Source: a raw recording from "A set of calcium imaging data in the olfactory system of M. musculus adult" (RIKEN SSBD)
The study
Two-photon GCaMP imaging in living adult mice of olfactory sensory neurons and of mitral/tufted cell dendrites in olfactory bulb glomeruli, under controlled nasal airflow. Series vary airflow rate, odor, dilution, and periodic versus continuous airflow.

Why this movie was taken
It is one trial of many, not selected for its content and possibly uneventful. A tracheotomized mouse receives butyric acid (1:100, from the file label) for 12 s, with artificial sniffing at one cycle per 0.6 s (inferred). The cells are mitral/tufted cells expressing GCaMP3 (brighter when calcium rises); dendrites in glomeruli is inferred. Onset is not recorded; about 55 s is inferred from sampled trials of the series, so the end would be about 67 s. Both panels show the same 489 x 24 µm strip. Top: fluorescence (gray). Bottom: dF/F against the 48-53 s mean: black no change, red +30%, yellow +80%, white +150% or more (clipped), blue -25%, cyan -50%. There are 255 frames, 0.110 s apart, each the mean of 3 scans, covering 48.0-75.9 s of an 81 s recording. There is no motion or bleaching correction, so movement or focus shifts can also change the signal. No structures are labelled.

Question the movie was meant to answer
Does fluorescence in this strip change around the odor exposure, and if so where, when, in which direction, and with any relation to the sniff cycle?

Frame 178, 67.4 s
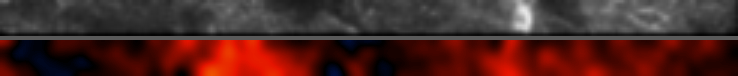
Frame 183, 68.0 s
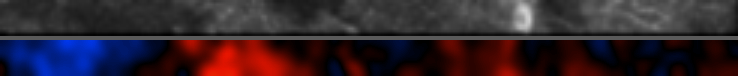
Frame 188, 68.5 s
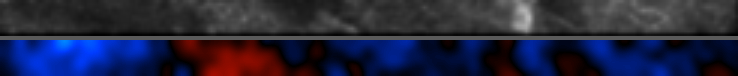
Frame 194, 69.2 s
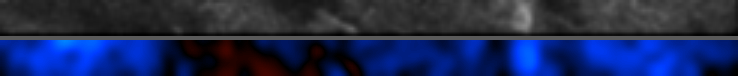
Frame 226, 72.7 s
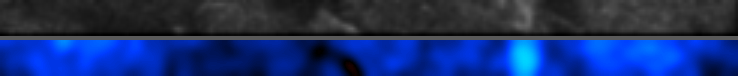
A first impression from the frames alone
The post-odor calcium deficit maps onto pre-odor clean-air ripple size, not onto odor response size. Seen: the tissue beyond the bright cell and the far end rippled most before odor and end about 20-28% below baseline. The far end's neighbor had the strongest sustained odor response but barely rippled before odor, and ends only about 10-11% below. Established: clean airflow can drive olfactory sensory neurons, and odor can adapt them for a long time. Inference: the pre-odor 'baseline' contains sniff-driven firing, and odor exposure removes it. The undershoot would then be lost mechanosensory or airflow drive rather than after-inhibition scaled to excitation. If so, a glomerulus could lose its airflow signal in proportion to how airflow-sensitive it is, even when the odor drove it only moderately.

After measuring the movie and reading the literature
After odor, airflow-driven patches lose most baseline glow
In one mouse trial, seven patches of the brain's smell centre darkened after an odor roughly in step with how strongly they had pulsed with clean-air sniffs beforehand, not with how strongly the odor had excited them; a bright cell did not follow this rule.

The tests that would settle the cause could not be run: no logged airflow, no blank-valve or odor-free trial, no repeat trial, no sibling movie. What follows is one trial of one strip.

In a mouse breathing through a tracheal opening, air through the nose is set by the experimenter, and clean airflow can by itself drive bulb output neurons in time with the sniff (rat). The pre-odor 'baseline' is therefore not silence.

The first reader claimed that fluorescence lost after butyric acid follows the clean-air ripple rather than the odor response. In this trial it does. All 39 of 39 neuropil bins end below baseline with less ripple. Among seven territories, ripple and deficit are ordered alike in 20 of 21 pairs (r = 0.92, p = 0.008); odor response manages 14 of 21 (r = 0.19). No single territory carries it: leaving any one out gives 0.85-0.97. The far end's neighbour is the telling case: strongest mean odor response (+55%), small ripple before odor (1.9), deficit 10%.

Several measurements go against a simple reading. The bright cell falls 41% with an ordinary ripple, and including it lowers r to 0.63. Odor-period ripple also correlates (0.82). Odor mean adds a positive term once ripple and brightness are controlled (0.60). Non-sniff variability correlates moderately (0.50), so general resting activity may contribute.

Two additions came out. The ripple itself falls, to a median 20% of its former size, but a weak rhythm near 1.68 Hz remains in most territories, so a complete pump stop is unlikely. And deficit follows ripple lost a little better than ripple originally present (0.94 against 0.85 by bin; the bootstrap interval of the difference barely excludes zero). That helps explain the central stretch, which rippled like the far end, kept more ripple and fell less.

Processing could not easily have made this. Decoded colours match the gray panel, and raw gray values, with no division by baseline, give 0.94 against 0.24. Three-scan averaging samples the 0.6 s cycle about 5.5 times, reducing ripple equally everywhere; the 4 um blur is finer than the bins. The excerpt ends at 75.9 s, so recovery is unseen. Steady bleaching and strip-wide movement are unlikely; small focus change is not excluded.

Shown: the coupled fall of ripple and level, mapped to clean-air ripple. Inferred: loss of tonic airflow-driven activity. Untested: whether odor adaptation (nearest known: glomerular habituation after 30 s odor), weaker delivered airflow, or inhibition removes it. The probable source paper could not be opened; no readable paper reported the relation.

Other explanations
1. Delivered airflow weakened after odor (valve, pump, congestion), about 30%. It would darken each area by its airflow sensitivity, the pattern seen. Against total pump stop: a residual near 1.68 Hz in most territories. Unequal residual fractions (0.11-0.72 in neuropil) do not exclude a partial fall.
2. Bulb-wide post-odor inhibition or low excitability acting on resting activity, about 20%. For: bright cell falls 41%; positive odor term; non-sniff variability also correlates with deficit (0.50). Against: little tie to odor mean.
3. After-effect scaled to odor-period ripple (phasic odor drive), about 10%. For: r = 0.82 by territory. Against: the neighbour, with an odor ripple of 8.3 near that of far (9.3), falls 10% against 23%.
4. Lingering calcium hides the neighbour's undershoot. Its decay is slower (1.3 s), but its fitted asymptote is -10.8%, and asymptotes keep r = 0.84. Minor.
5. Common scaling by labelled or out-of-focus fluorescence. Against: the neighbour's large odor response with a small deficit; partial r 0.85 with F0 and odor controlled. Not excluded inside 'beyond'.
6. Movement or bleaching. Whole-strip mean shift at 71-76 s under 0.1 um, though the fixed spindle tracks 0.84 um off. Pre-odor drift is up to -0.65%/s in neuropil and -2.65%/s in the bright cell, but levels are flat after 71 s and fall at odor offset. Small focus change not excluded.

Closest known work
Nearest opened: PMC4585128. 30 s of odor depresses later glomerular odor responses in GCaMP2 mice for minutes, attributed to reduced peripheral input, with cross-habituation. Same: long adaptation after odor. Different: tests odor pulses, not the clean-air rhythm or resting level. What is left as new: that the post-odor deficit is arranged by clean-air ripple rather than odor response.
PMC3027679 (opened): in rats with controlled nasal flow, clean airflow synchronises many mitral/tufted cells and alters their firing. Same: clean air drives the pre-odor state. Different: in the passages read, no post-odor loss mapped to airflow sensitivity.
PMC7378796 (opened): respiration locking of sensory terminals and mitral/tufted cells, citing Iwata 2017; no post-odor deficit in the passages read.
PMC6597857 (opened): artificial inhalation with MTC imaging; clean-air responses rare at 0.25 Hz (9.5% of superficial tufted, 0 mitral); no such relation in the passages read.
PMC8369031 (opened): adaptation review; the words searched gave no match to this.
PMC8691435 (abstract only): honey bee airflow and odor superposition.
PMC4672005 (abstract only): MTC odor adaptation during exposure.

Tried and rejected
Pump simply stops: disfavoured by a residual line near 1.68 Hz, 3.8-5.8 times noise in four of six areas, 2.1 in the neighbour, 1.2 in the bright cell.
Detector offset, colour decoding and division by F0 as source of the correlation: rejected.
A single territory carrying the result: rejected, leave-one-out 0.85-0.97.
Slow odor tail, steady bleaching: rejected as main causes.
First motion script failed, rerun. Phase comparison as proof of one pump clock dropped: a 0.01 Hz error over 20 s gives 72 degrees. First colour decoding was wrong for reds and yellows, replaced.

